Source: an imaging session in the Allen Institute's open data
# Inhibitory neurons in visual cortex keep signalling a motionless grating

A change on the screen sets off a brief surge in most inhibitory neurons of upper primary visual cortex (V1). In this mouse, it left behind a more selective pattern, which specified the grating's orientation while it stayed on. More than half of the interneurons also distinguished two horizontal gratings that apparently differed only in where the light and dark bars fell, and they kept those preferences for an hour. For the matching pair of vertical gratings, their preferences dissolved within minutes.

The session also contains a natural experiment. The mouse performed almost without a miss for 24 minutes and then quit, while the stimuli continued for another 36. The first quarter second of the inhibitory response barely registered the difference. The long rests that followed revealed a small group of cells that grew more active as the animal stayed still.

## The circuit and the experiment

Cortical interneurons fall into a few families. Parvalbumin cells inhibit the cell bodies of excitatory neurons, and somatostatin cells inhibit their dendrites. VIP cells mainly inhibit other interneurons, and neurogliaform cells, common near the surface, supply slow and diffuse inhibition. Here all inhibitory families were targeted with the calcium indicator jGCaMP8s, so any assignment of a cell to a family is a guess.

The animal was a three-month-old female. Eight planes, each 400 µm across and lying 42 to 312 µm deep, were imaged about 11 times a second, covering roughly layers 1 to 3. The account rests on 466 cell bodies, leaving out those at the image borders and likely duplicates. Activity is given as percent fluorescence change over baseline (ΔF/F), and differences as percentage points. Counts of responsive or selective cells allow for 5% false discoveries.

In this early stage of change-detection training, a static grating stays on the screen with no blank intervals. At unpredictable moments it turns by 90°, and a prompt lick earns water. There were 306 such changes, typically 9 s apart, among four gratings; 24 came with free water. By the usual convention two gratings are vertical and two horizontal. The members of each pair are 180° rotations of one another, which I take to shift or swap their light and dark bars, a difference in spatial phase. The images themselves were not available to confirm this.

The mouse was impulsive but was using the screen. In the first 24 minutes she caught 78 of 79 changes, with a median reaction time of 0.38 s. Licks at comparable moments without a change would have scored about 37%, and premature licks cut short 247 of 340 trials. After earning about 0.8 ml she stopped, and caught only 1 of the next 203 changes. She hardly ran at any point, so movement here means jerks, shuffling and slow steps on the wheel.

## A brief surge gives way to a selective plateau

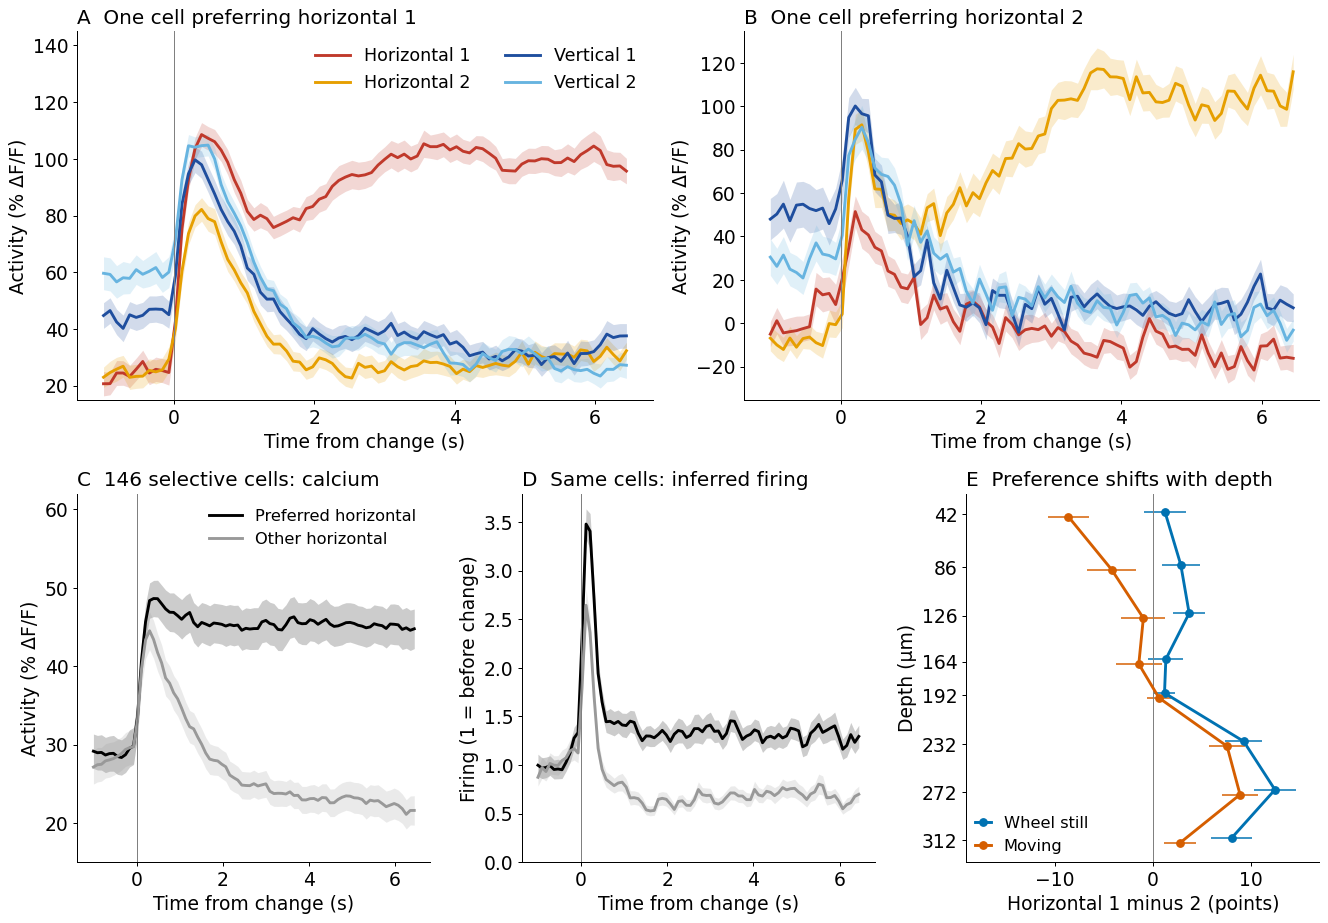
*A, B: two strongly selective cells. C, D: cells chosen for their selectivity while the mouse worked, shown after she quit. E: mean preference of all cells at each depth. Shading and bars are standard error.*

Between 2.5 and 6.5 s after a change, 292 cells (63%) distinguished horizontal from vertical, with movement, licking and slow drift accounted for. Of these, 251 favoured horizontal. The bias in overall activity was modest, 25% against 20%, and smaller when the wheel was still.

Almost as many cells, 274 (59%), distinguished the two horizontal gratings from each other, by a median of 13 points. Shuffled labels yielded about one such cell. A readout of the population trained on one part of the session identified the horizontal grating in all 152 presentations when tested on the other part. It identified orientation in 304 of 305.

The 146 most selective cells rose from 28% to 47% just after their preferred horizontal grating appeared, and to 42% for the other one. They then settled at 45% and 23%. The gap took about 1 s to reach half its final size, but that delay probably belongs mostly to the slow calcium signal. In firing inferred from the fluorescence, the gap was fully open within 0.3 s. Across the population, the first quarter second already identified the horizontal grating 88% of the time. The preference was thus present from the start, riding on a surge common to both gratings. Some cells did also dip after the surge and climb again, which lingering calcium alone cannot produce.

The plateau did not fade. In 20 long presentations, all while the mouse was licking and moving, the population still gave the correct orientation 16 to 20 s after the change, with undiminished separation. With the wheel still, it was correct at 8 to 11 s in all 19 cases. The preferences were not borrowed from the surrounding mesh of labelled processes, the neuropil. Just as many cells were selective with its signal subtracted in full, and 261 of the 274 leaned the same way with no subtraction.

Interneurons in mouse V1 are generally described as weakly tuned, as in the survey of identified types by Bugeon and colleagues (2022). The surge fits that description better than the plateau: inferred firing was about a third higher for the preferred grating at first, and nearly double later. One possible reason is that an abrupt change briefly drives many kinds of excitatory cell, whereas a standing image sustains only those whose receptive fields match its bars. The plateau could reflect local brightness as well as edge position, and four gratings cannot separate the two.

## Deep cells favour one grating, and shallow cells the other during movement

Below 200 µm, 110 selective cells preferred the grating called horizontal 1 and 46 preferred horizontal 2. In the two planes above 100 µm the balance reversed, to 12 against 35.

The deep bias held in either state, averaging 10 points with the wheel still and 7 with it moving. The shallow reversal appeared only with movement. Shallow cells then favoured horizontal 2 by 6 points on average, whereas in stillness they leaned an unreliable 2 points towards horizontal 1.

Within a plane, opposite preferences were intermingled. Selective cells less than 50 µm apart agreed 57% of the time, the same as cells more than 150 µm apart. The cells were therefore not simply marking out a light and a dark stripe across the cortical map.

One possible cause of the depth difference is competition between families. Somatostatin and VIP cells inhibit each other and have complementary contrast preferences (Millman and colleagues, 2020). If horizontal 1 put an effective edge in this column's receptive field, it might drive deeper somatostatin and parvalbumin cells, which would hold down shallower cells. Horizontal 2 would leave those cells free to respond to movement. This is a guess, since neither receptive fields nor connections were measured.

## Preferences between vertical gratings last only minutes

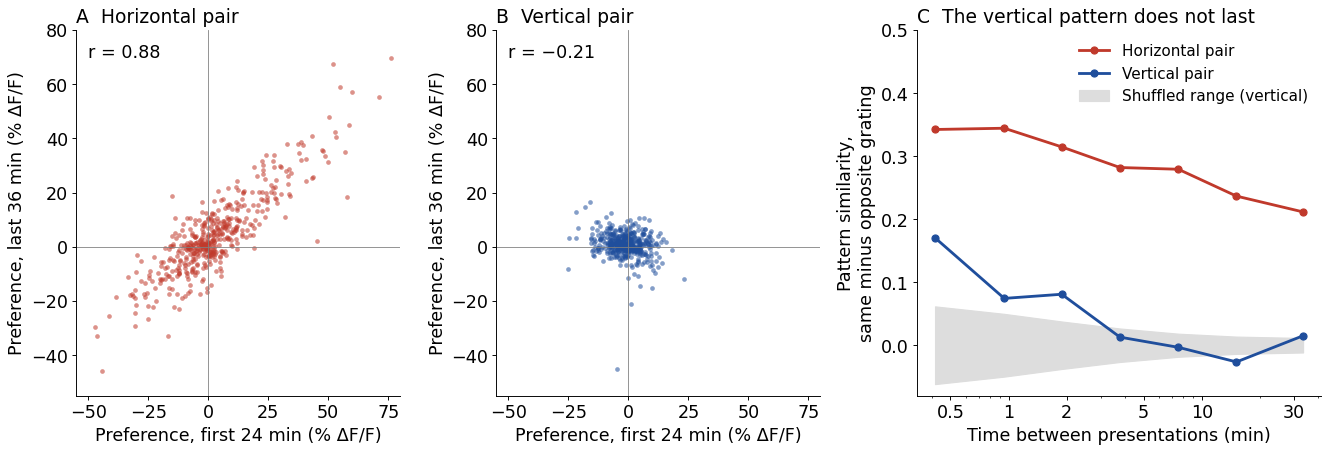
*A, B: each dot is one cell's activity difference between the two gratings of a pair, early and late in the session. Two extreme cells lie outside panel A. C: how much more alike the population patterns are for repeats of one grating than for opposite members of a pair.*

Over the whole hour, only about 10 cells distinguished the two vertical gratings, against 274 for the horizontal pair. Horizontal preferences early and late in the session were nearly identical (correlation 0.88). Vertical preferences did not carry over (−0.21).

Yet the population could tell the vertical gratings apart over short spans. Two presentations less than 80 s apart evoked more similar patterns if they showed the same vertical grating, by a margin that none of 2,000 shuffles reached. The advantage was gone at separations of about four minutes. Comparison with presentations in the surrounding two minutes identified a vertical grating 75% of the time. Comparison with presentations more than ten minutes away gave 49%, which is chance. For horizontal gratings the figures were 95% and 93%. The short-lived vertical pattern was evident only after the mouse quit, giving 81% correct against a near-chance 58% while she worked.

A drifting microscope cannot easily explain this, because horizontal and vertical gratings alternated throughout and were seen by the same cells. The contrast also held among the 291 cells with the steadiest brightness.

The likeliest cause is the eye. Head-fixed mice shift their gaze almost entirely sideways: 96.6% of saccades fell within 45° of horizontal in a large survey (King and colleagues, 2023). A sideways shift slides horizontal bars along their own length and leaves the retinal image much as it was. The same shift carries vertical bars across each receptive field, so a cell's preferred grating can become the other one. On this reading the interneurons are faithful to the retina, and the apparent instability of their tuning comes from where the mouse is looking.

No eye record was available, and the indirect evidence is mixed. Saccades in head-fixed mice accompany attempted head movements (Meyer and colleagues, 2020), and the vertical similarity advantage was indeed smaller across restless intervals than across quiet ones, 0.07 against 0.17. But the horizontal advantage also fell, from 0.36 to 0.29. And if movements swept vertical bars across the retina, they should evoke larger surges with a vertical grating on the screen. As shown below, they did not.

## The surge outlasts the mouse's interest

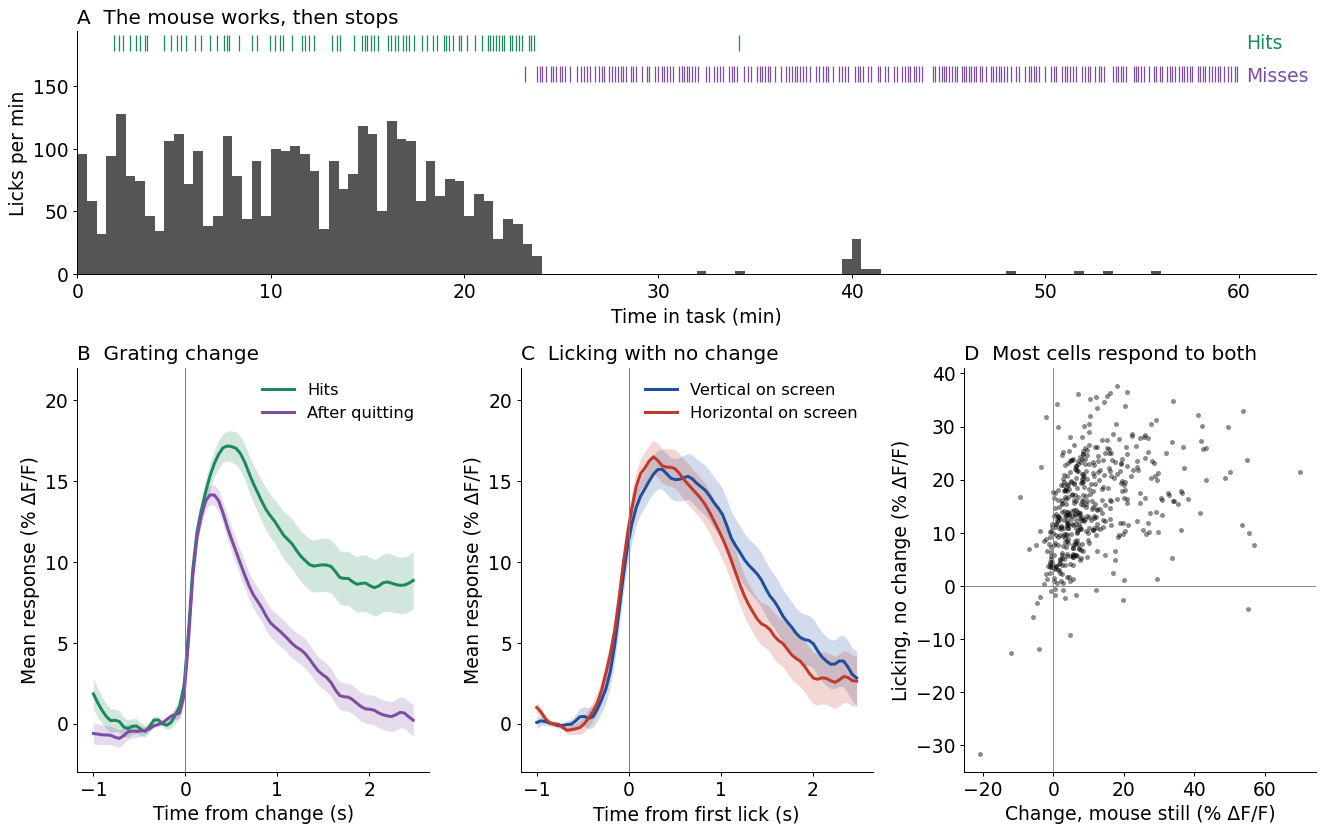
*A: behaviour across the hour. B, C: mean response of all cells to changes and to premature licks. D: the two responses in each cell. Absolute times are uncertain by tens of milliseconds.*

Changes excited 396 cells (85%), including 93% of those below 200 µm and 66% of those above 100 µm. With the mouse no longer responding, mean activity peaked about 0.3 s after the change and had halved by about 0.85 s.

The cells rose at different, repeatable speeds. Among 351 strong responders, the time to half of peak spanned about 150 ms from the 10th to the 90th percentile, though only 50 ms before neuropil correction. Each cell kept its place between separate blocks of trials (rank correlation 0.79). The deeper plane led in all four simultaneously scanned pairs, but by only 10 to 25 ms, and no more for distant planes than for adjacent ones. This is weak evidence for excitation ascending from layer 4, and the order may reflect calcium handling as much as firing.

Quitting left the start of this response intact. In the first quarter second, the population rose by 11.8 ± 0.7 points on hits and 11.3 ± 0.5 after the mouse had stopped (mean ± standard error across trials). The same cells carried it, with a correlation of 0.91 between their response sizes in the two periods. The responses parted only around the time of the lick, reaching 14.8 against 8.2 points between 0.5 and 1 s.

The mouse's failures therefore did not come from a loss of the visual signal in these cells. She also left 18 of 19 free drops of water unlicked for at least 5 s, so satiety is the simplest explanation. The later excess on hits need not signal a decision or a reward, because unrewarded licking was more than enough to produce it.

## A premature lick excites interneurons as much as a real change

While she was working, the mouse often began licking with nothing new on the screen. Across 220 such bouts, 443 cells (95%) became more active, and the population rose by 15 points. A real change seen by the motionless mouse produced 11. The rise reached a fifth of its peak about 0.2 s before the tongue touched the spout. The wheel began to stir at about that time too, so the cells accompany the start of the action and cannot be said to predict it.

This surge was similar with vertical and horizontal gratings on the screen, 14 and 15 points, which argues against a mainly retinal origin. It need not be specific to licking: 98% of bouts came with a jerk of the wheel, and wheel movements without a lick raised activity by 11 points. Still, it was nearly full size, 13.7 points, in the quarter of bouts with the least wheel movement. Brain motion should brighten some cells and dim others, yet only nine cells fell.

The two surges used mostly the same neurons, with 389 cells excited by both, but in different proportions. Response sizes correlated at only 0.39 across cells, although each was highly repeatable (0.96). On held-out trials the population distinguished licks that followed a change from premature licks about 97% of the time. A false start thus did not look like a replay of a visual change. More probably a separate motor or arousal input reaches most of the network, directly or through local excitatory cells. Locomotion is known to raise activity in several interneuron families (Dipoppa and colleagues, 2018). Here a lick and a twitch were enough.

## A small group of cells climbs during rest

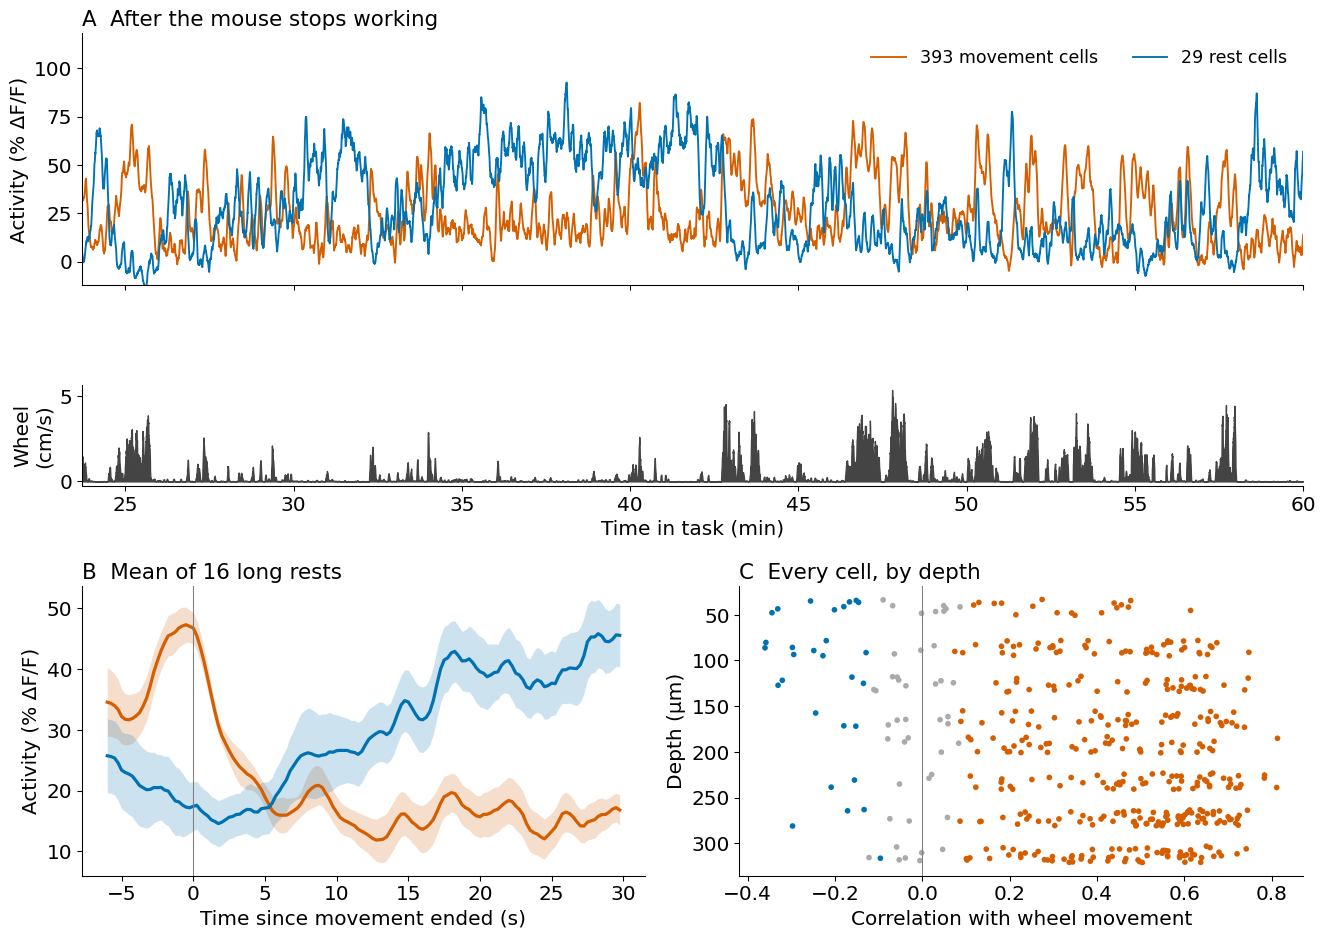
*A: mean activity of cells that rise or fall with movement, with wheel movement below. B: the same groups after movement ends. C: each cell's relation to movement; grey cells have no reliable relation.*

After quitting, the mouse alternated between shuffling and stillness. Most interneurons, 393 (84%), followed her movement, averaging 50% while she moved and 13% while she was still. Another 29 (6%) did the reverse, averaging 13% and 44%, though only about two-thirds of them did so before neuropil correction.

The two groups ran on different clocks. The movement cells fell back within about 5 s of the wheel stopping. The rest cells stayed low for those seconds and then climbed, from 20% at 3 to 8 s to 41% at 20 to 30 s. They rose in 15 of the 16 rests that lasted at least half a minute, and in 14 of them without neuropil correction. Cells picked out in the first half of this period rose in five of the six later rests.

The rest cells were not simply silenced by any action. Most were briefly excited by premature licks, and 21 of the 29 by grating changes. What lowered them was sustained activity, and their slow recovery suggests that they follow a waning of arousal. Bugeon and colleagues (2022) found that certain interneurons, including putative parvalbumin basket cells, a neurogliaform subtype and a putative layer 1 VIP type, fire most in resting, synchronised states. They related this to the cells' acetylcholine receptors. Slow withdrawal of acetylcholine is a plausible mechanism here, but arousal was not measured.

Rest cells made up 12% of cells above 170 µm and 2% of those below. That gradient is uncertain. The shallow planes drifted most in brightness, and among the steadiest cells the share was about 3% at both depths. The climb itself is harder to blame on focus, since it appeared both in cells that brightened over the hour and in cells that dimmed.

## Some cells rise when the grating ends

Twenty-three cells, 14 of them in the top two planes, appeared to be suppressed by changes. Only two actually dimmed before neuropil correction, so they are better described as sitting out the surge. They were largely distinct from the rest cells, with four in common.

When the last grating ended, presumably leaving a blank screen, all 23 became more active although the wheel was still. Over the following quarter minute they rose by 48 points, against 14 for other cells, a gap matched in only 1 of 700 comparison windows. The tenth of cells most excited by changes instead fell by 27 points. The 23 had also been more active before the first grating appeared, by 27 points against 4 for other cells.

The grating may have restrained these cells, but it did not silence them, since movement drove them about as high with it on the screen. Known candidates are VIP cells suppressed by high contrast (Millman and colleagues, 2020) and the Sncg family, which gratings almost uniformly inhibit (Bugeon and colleagues, 2022). With one onset and one offset, this is the most tentative finding.

## What this session adds

In this one mouse, overlapping sets of interneurons carried signals on three time scales. Surges of a second or less marked a visual change or the start of an action. Plateaus of many seconds reflected the grating on the screen. Slower exchanges between a large and a small group of cells followed activity and rest. A single session cannot show whether training shaped any of these. It does make a testable prediction: with gaze position known, the vertical gratings should prove as reliably encoded as the horizontal ones.

